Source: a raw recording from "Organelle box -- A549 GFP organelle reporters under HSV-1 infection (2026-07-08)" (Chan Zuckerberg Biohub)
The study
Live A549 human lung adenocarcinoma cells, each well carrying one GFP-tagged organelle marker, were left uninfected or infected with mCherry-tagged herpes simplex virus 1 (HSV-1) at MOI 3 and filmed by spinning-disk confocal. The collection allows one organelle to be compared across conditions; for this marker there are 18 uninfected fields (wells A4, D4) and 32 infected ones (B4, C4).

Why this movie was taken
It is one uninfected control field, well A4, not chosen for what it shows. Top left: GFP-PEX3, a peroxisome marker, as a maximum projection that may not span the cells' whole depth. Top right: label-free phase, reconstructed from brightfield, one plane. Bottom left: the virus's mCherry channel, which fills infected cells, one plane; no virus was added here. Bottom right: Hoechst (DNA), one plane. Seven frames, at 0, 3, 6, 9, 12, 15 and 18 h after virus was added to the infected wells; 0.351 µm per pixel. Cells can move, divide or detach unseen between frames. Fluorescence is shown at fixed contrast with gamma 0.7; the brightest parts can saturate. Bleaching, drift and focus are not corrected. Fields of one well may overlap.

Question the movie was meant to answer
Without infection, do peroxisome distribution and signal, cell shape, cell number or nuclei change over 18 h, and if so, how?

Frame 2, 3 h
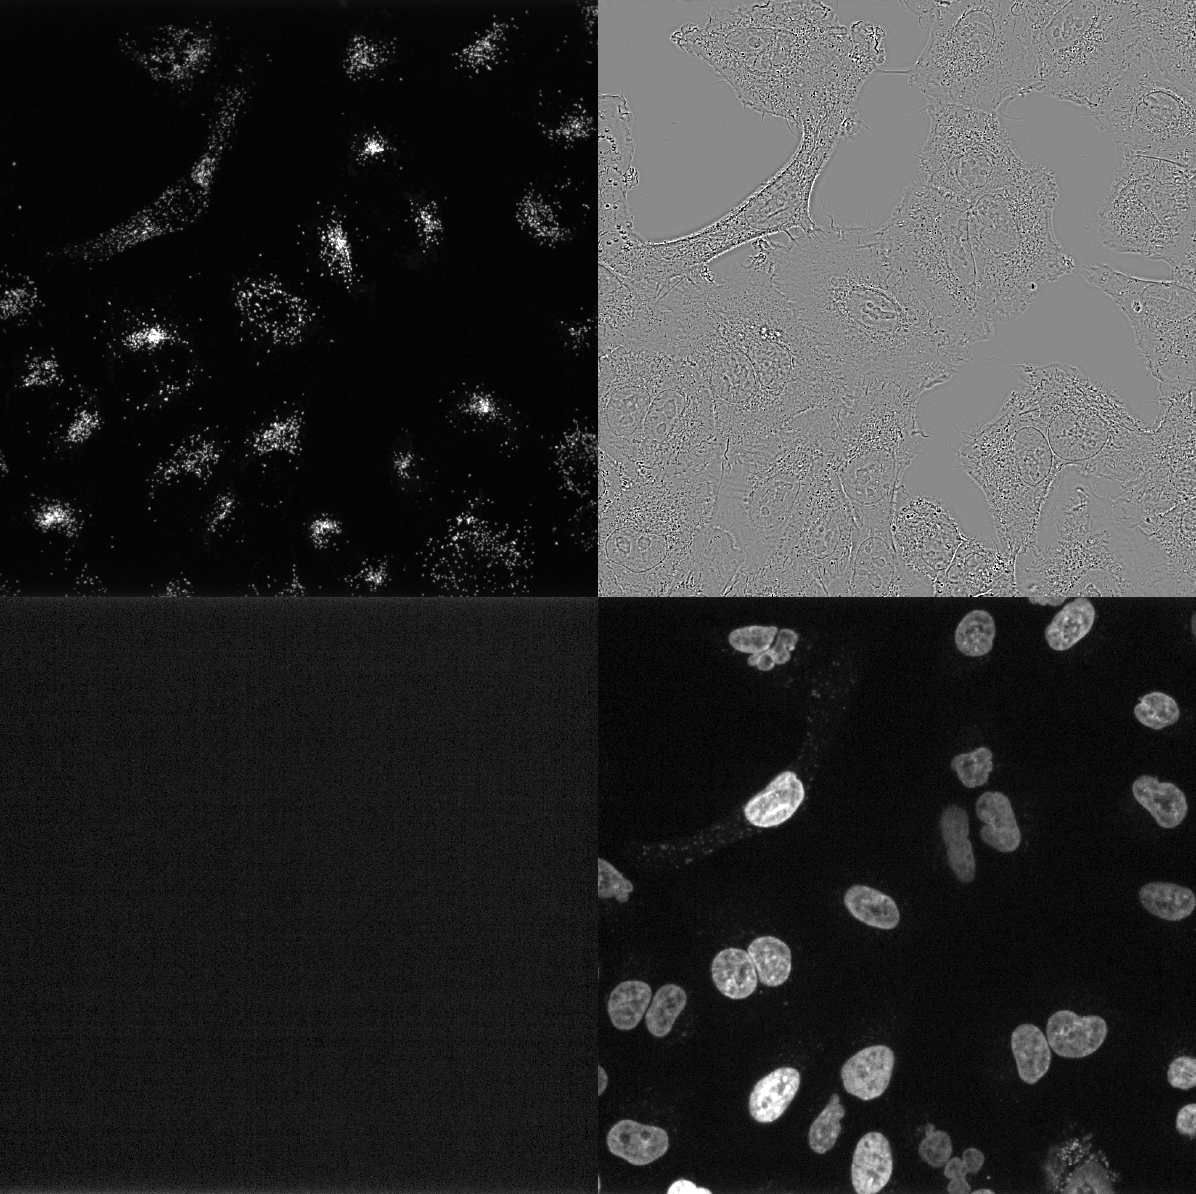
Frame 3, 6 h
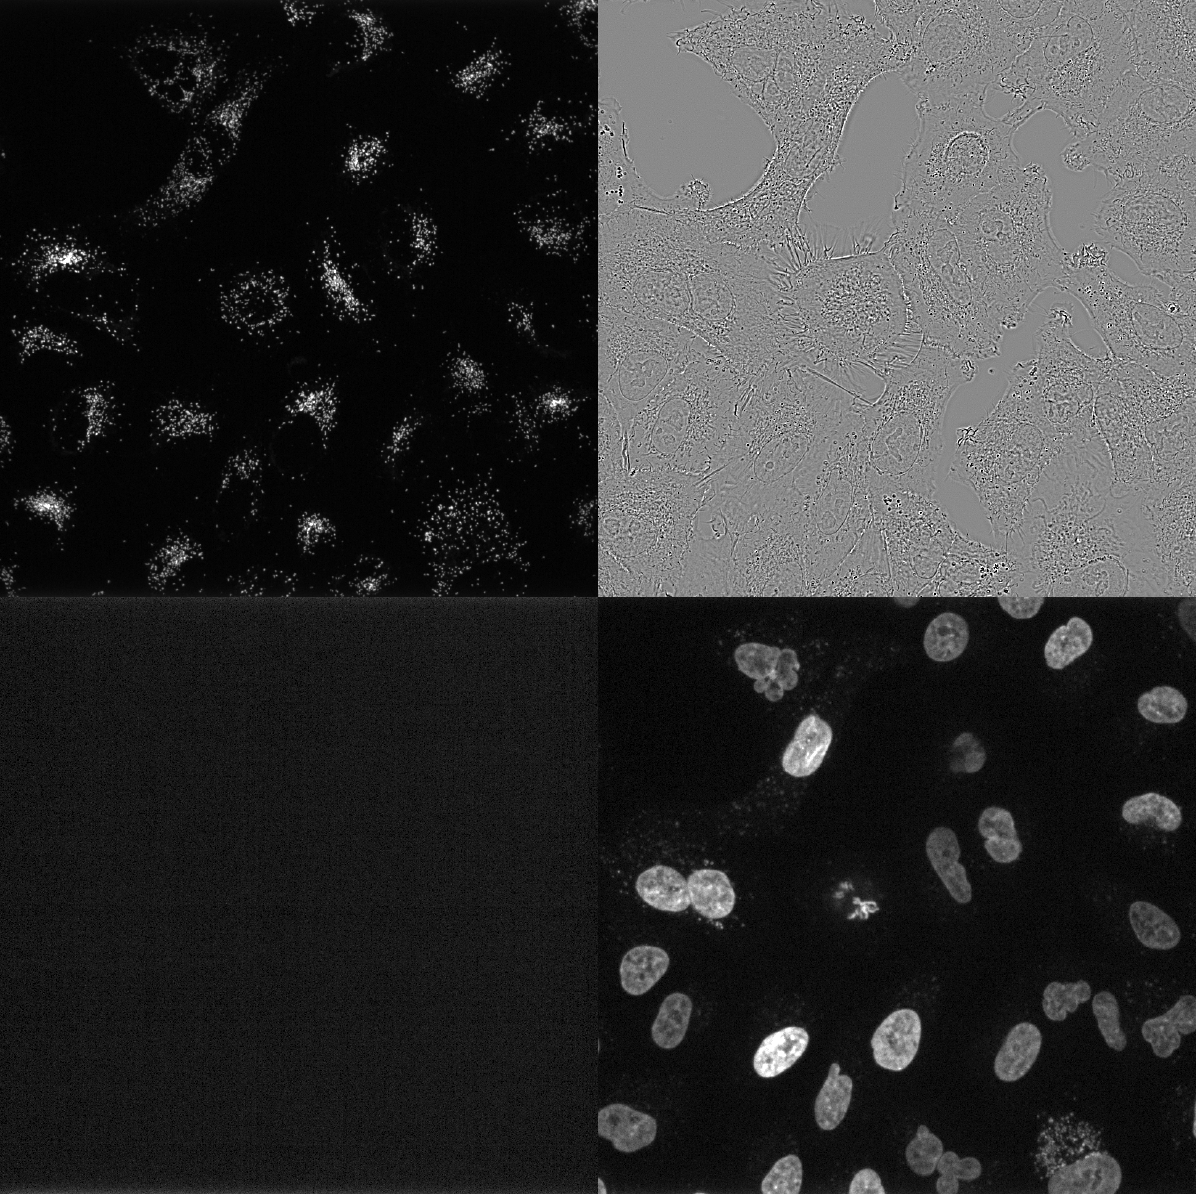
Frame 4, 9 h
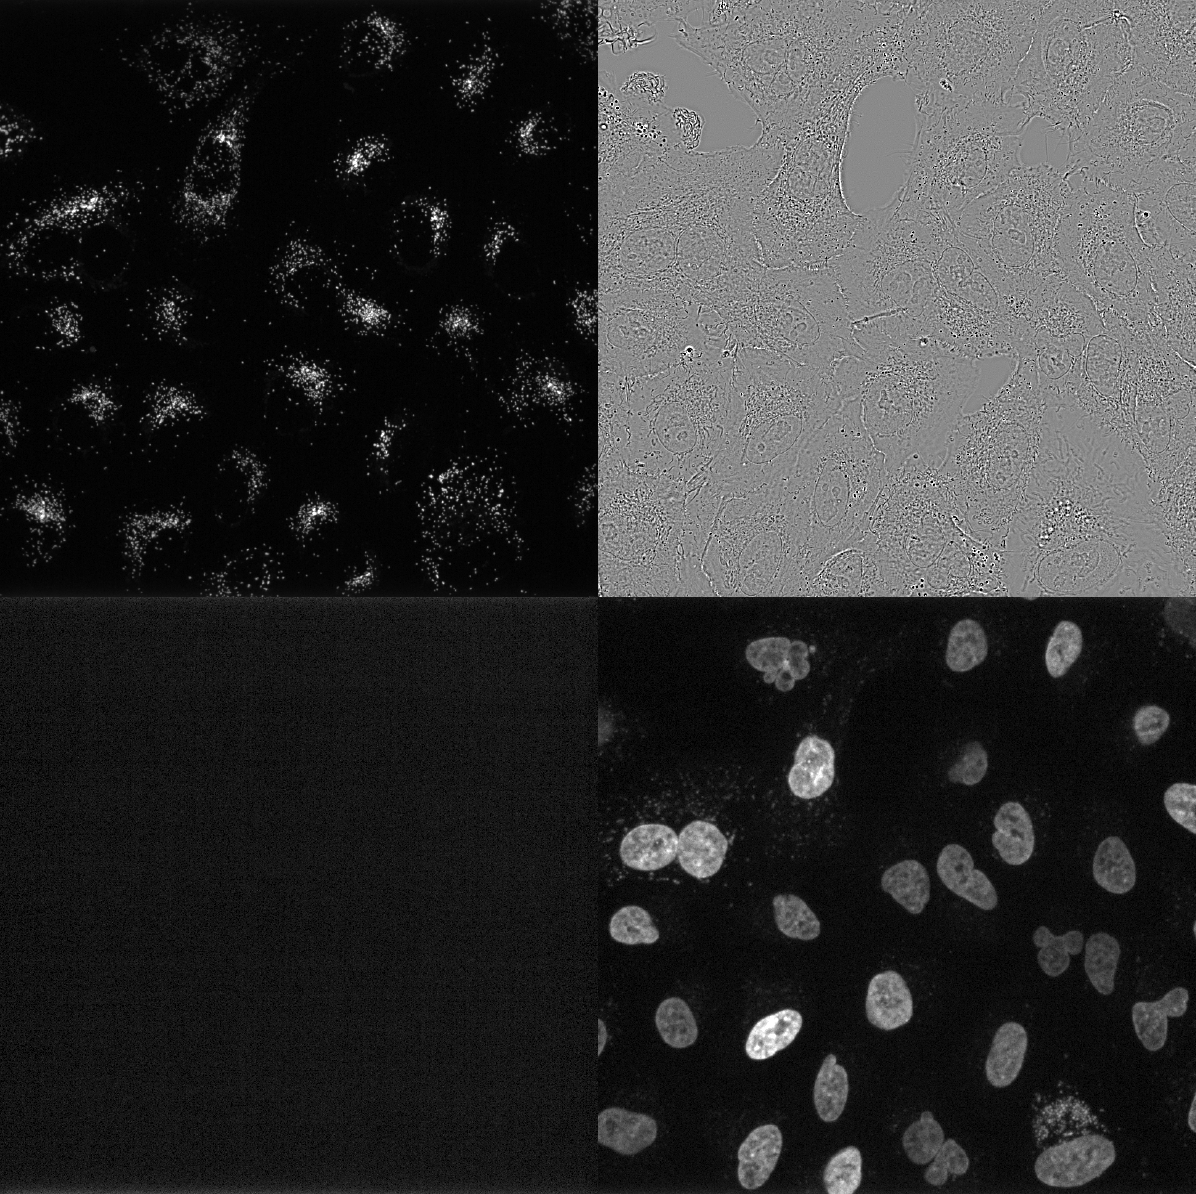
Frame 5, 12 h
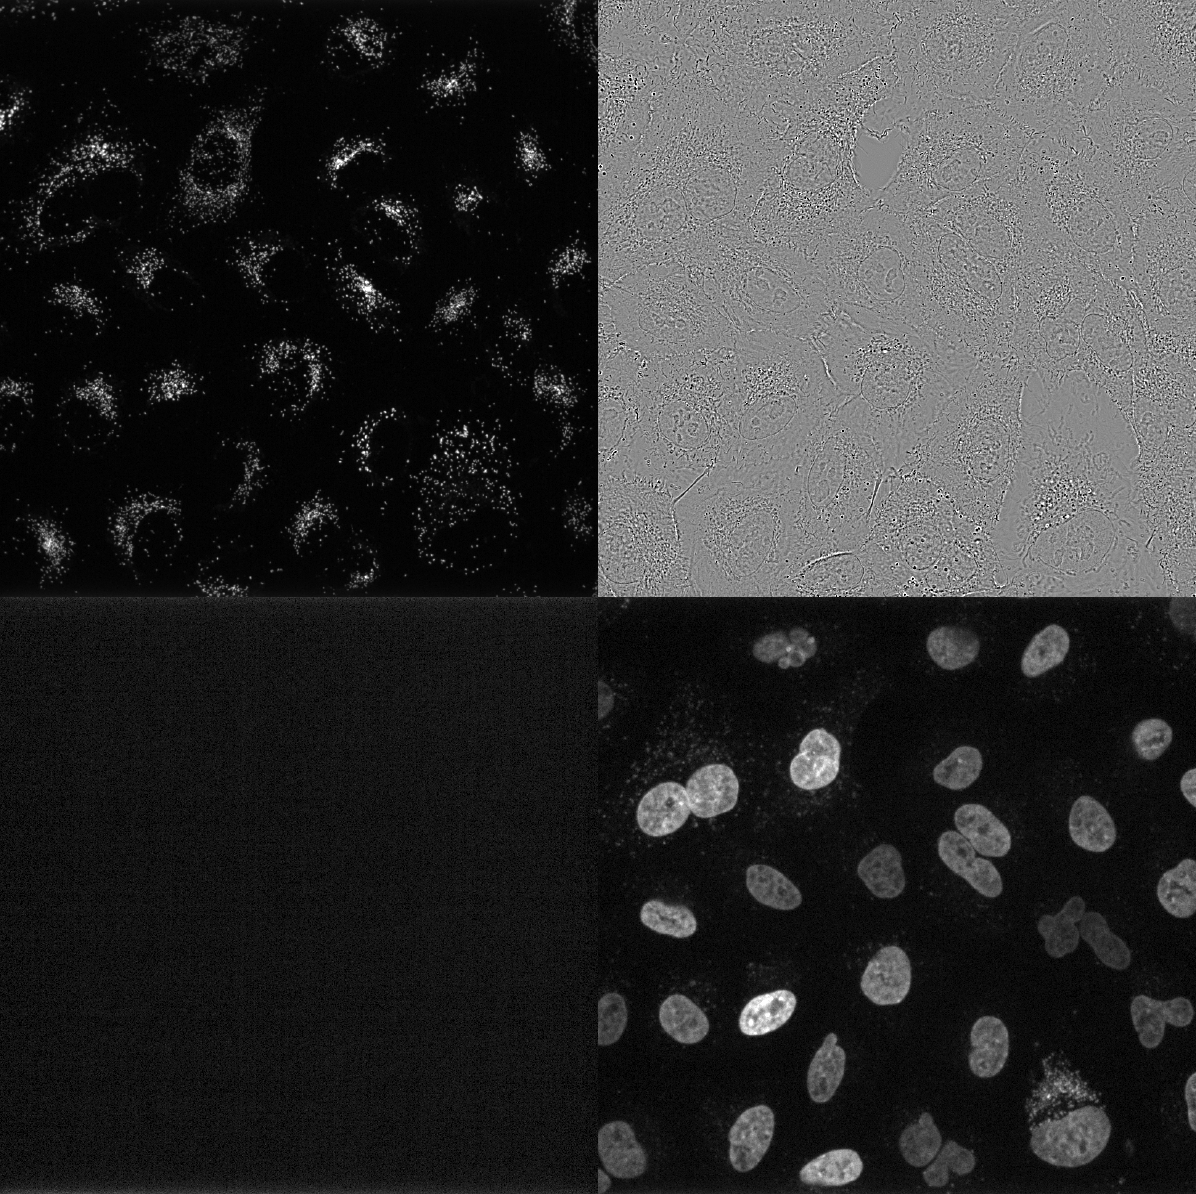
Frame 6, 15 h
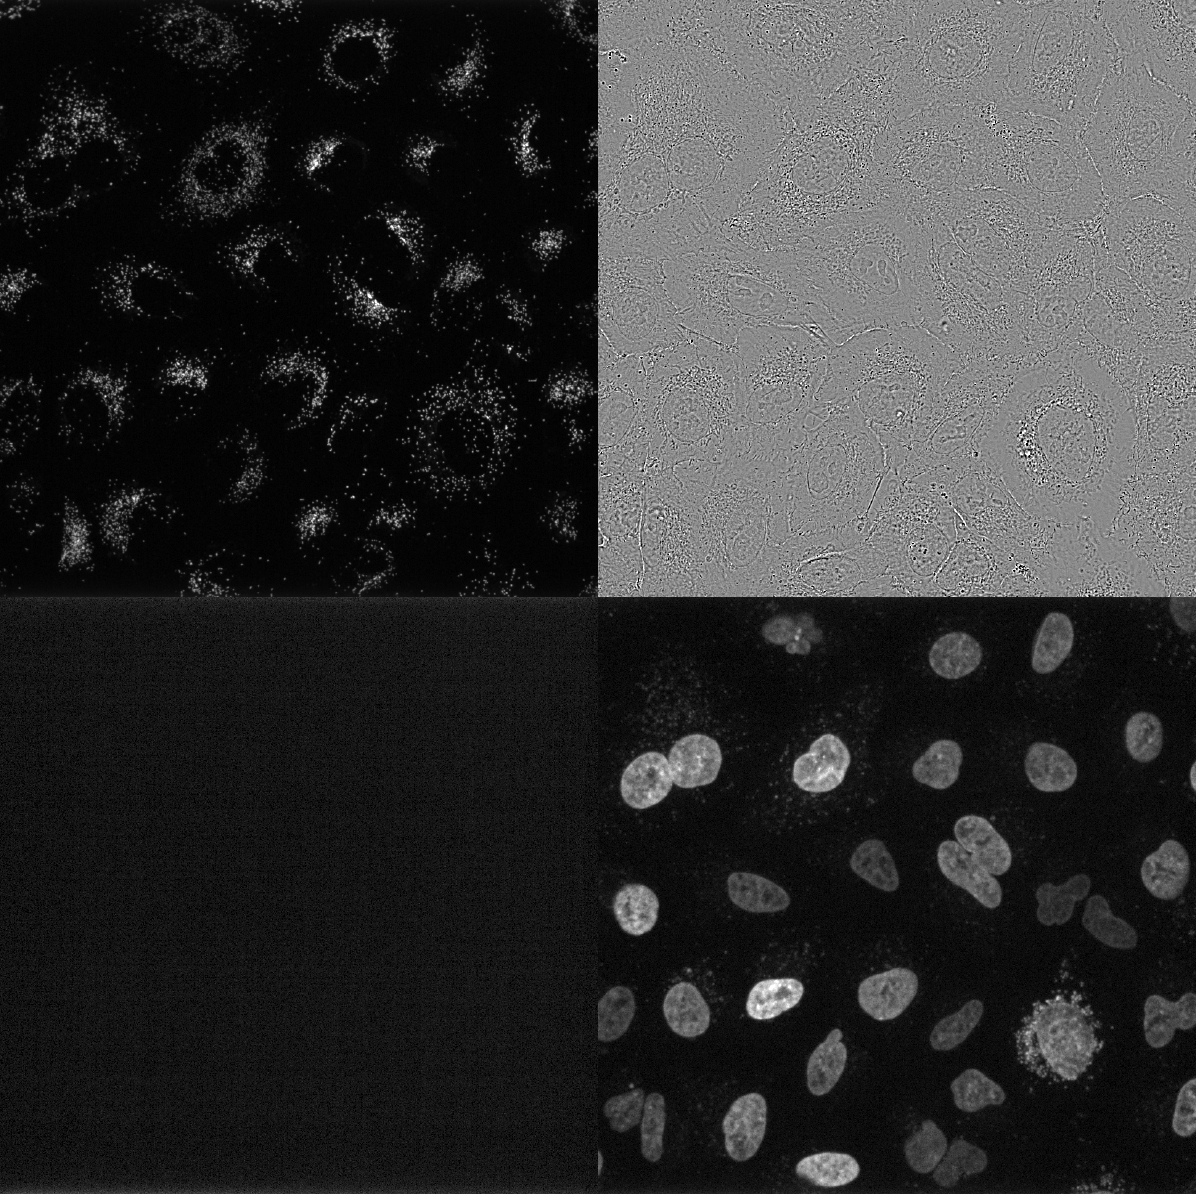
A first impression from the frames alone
Peroxisomes spread into a perinuclear ring in three cells that were in mitosis or had probably divided by the next frame. Seen: the mid-sheet cell has scattered, encircling PEX3 puncta at 3 h and condensed chromosomes at 6 h. The upper and granular cells have PEX3 rings at 15 h and are probably replaced by two nuclei each at 18 h. Most neighbours keep one-sided juxtanuclear clusters. Inference: loss of the one-sided cluster may mark G2 or prophase, when the interphase microtubule array is remodelled, and it would help both daughters inherit peroxisomes. The once-elongated cell has a ring at 15-18 h with no division seen, so a ring is not sufficient. It may be a common effect of a large or well-spread cell. Three cases chosen after the fact is weak evidence.

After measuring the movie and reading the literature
Peroxisomes somewhat more spread just before division
In uninfected lung cancer cells, peroxisomes were on average somewhat more spread around the nucleus in the last frame before division than in cells with similar nuclei, clearly in only one of two wells, and a full ring did not reliably predict division.

Most A549 cells in this uninfected field hold their peroxisomes in a one-sided cluster beside the nucleus. The first reader picked three cells whose peroxisomes encircled the nucleus and which then divided. All three are real. The question is whether the ring has to do with division or only with being a large cell.

The test the reader named comes out against a simple link. Among nuclei of 1900-2700 px, 10 of 54 with a full ring divided by the next frame, against 19 of 189 without one (p=0.10); within two frames the rates were equal, 10 of 41 and 40 of 161. Of 35 mothers measured just before division, 21 lacked a full ring, and large cells can keep rings for many hours without dividing. A ring is neither necessary nor a reliable sign.

A weaker statement survives. On average peroxisomes were more evenly spread around the nucleus in mothers than in cells matched for movie, nuclear area and density: entropy +0.081 over 34 mothers, p=0.00025. The excess holds with one value per control track, with nuclear shape matched, with doubtful mothers dropped and at four other measurement settings. In 29 cells followed back one frame, spread rose by 0.11 in the last interval against 0.02 in controls, so the change comes late.

Its reach is limited. It is clear in well A4, even without the three named cells (+0.123, p=0.001), and not in well D4 (+0.028, p=0.41). Counted by sign, 23 of 34 mothers exceed their matched mean (p=0.058). Two of four measures lose significance without the main movie. Whole-cell spreading could not be measured, so a size effect is not excluded. Maximum projection can exaggerate a ring; I used puncta outside the nuclear outline, but cell depth was unavailable.

No paper accompanies the data. The nearest result I opened is the Golgi in RPE1 cells, which spreads from a compact G1 cluster to encircle the nucleus in G2 along microtubules. Peroxisome papers that I opened describe spindle-pole clustering in mitosis, and a review legend mentions even redistribution at prophase. What may be new is only the average pre-division shift of peroxisomes at matched nuclear size. That it occurs in G2, depends on microtubules or helps inheritance is inference. Scoring all 18 control fields with a cell-cycle reporter and whole-cell area would settle it.

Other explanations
1. Large or well-spread cells show rings at any stage. For: area predicts division better (AUC 0.78); entropy rises with nuclear area (rho 0.32); large cells keep rings for three or more frames; within the size window rings do not predict division significantly; effect is clear only in A4. Against: mean excess survives nuclear-area matching. Whole-cell area was not measured, so this cannot be excluded. About 30%.
2. Nuclear geometry: mothers' nuclei are rounder (eccentricity 0.63 v 0.71). Against: excess survives matching on solidity and eccentricity (+0.083, p=0.001). About 5%.
3. Projection or threshold. The maximum projection can lay peroxisomes above or below the nucleus onto it and exaggerate a ring; only puncta outside the nuclear outline were used for entropy. Against: four other settings and signal matching agree. But a flatter or rounder cell would project differently and depth was not available. About 5%.
4. Chance or well-specific effect from two wells. For: D4 null. Against: A4 without the named cells p=0.001. About 10%.

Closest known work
Nearest: PMC7290758 (opened). In RPE1 cells the Golgi is compact in G1, spreads around the nuclear equator through S phase to encircle the nucleus in G2, needs microtubules and not centrosomes, and regathers in late prophase. Same: one-sided cluster to perinuclear spread before division, variable between cells. Differs: Golgi, RPE1, staged cells. Left as new: a size-matched average shift of peroxisomes in A549 in the last frame before division.
PMC2633614 (opened): peroxisomes even in the cytoplasm in HEK293 interphase, clustered at spindle poles in mitosis (HEK293, HeLa; NIH3T3 late). No pre-mitotic ring in the passages read.
PMC6664238 (opened): review legend says peroxisomes are separated and evenly redistributed at prophase; its text says they cluster at spindle poles. No size-matched test.
PMC12033372 (opened): peroxisome age in stem-cell division; no pre-mitotic ring in passages read.
PMC5888202 (abstract only): microtubule-dependent peroxisome motility through MIRO1.

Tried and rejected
- 'A full ring predicts division': not supported at matched nuclear size (10/54 v 19/189, p=0.10; two frames 10/41 v 40/161, p=1.0).
- 'Full rings are commoner in mothers by eye': not supported (9/35 v 6/34, p=0.56).
- Daughters were not clearly more compact than other cells: median entropy 0.55.
- First tracking script returned nothing; rewritten. 111 automatic division candidates, many of them lobed or split nuclei, reduced by inspecting Hoechst crops; I had already seen merged images, so this was not perfectly blind. The shuffled montage had recognisable named cells, so it was repeated without that movie.
- The track of the once-elongated cell broke after 3 h and was found again from 12 h as a persistent ring.
- Not run: whole-cell area, microtubules, cell-cycle reporter, 14 of 18 control fields, quantification of infected cells. Final literature search refused at the limit.

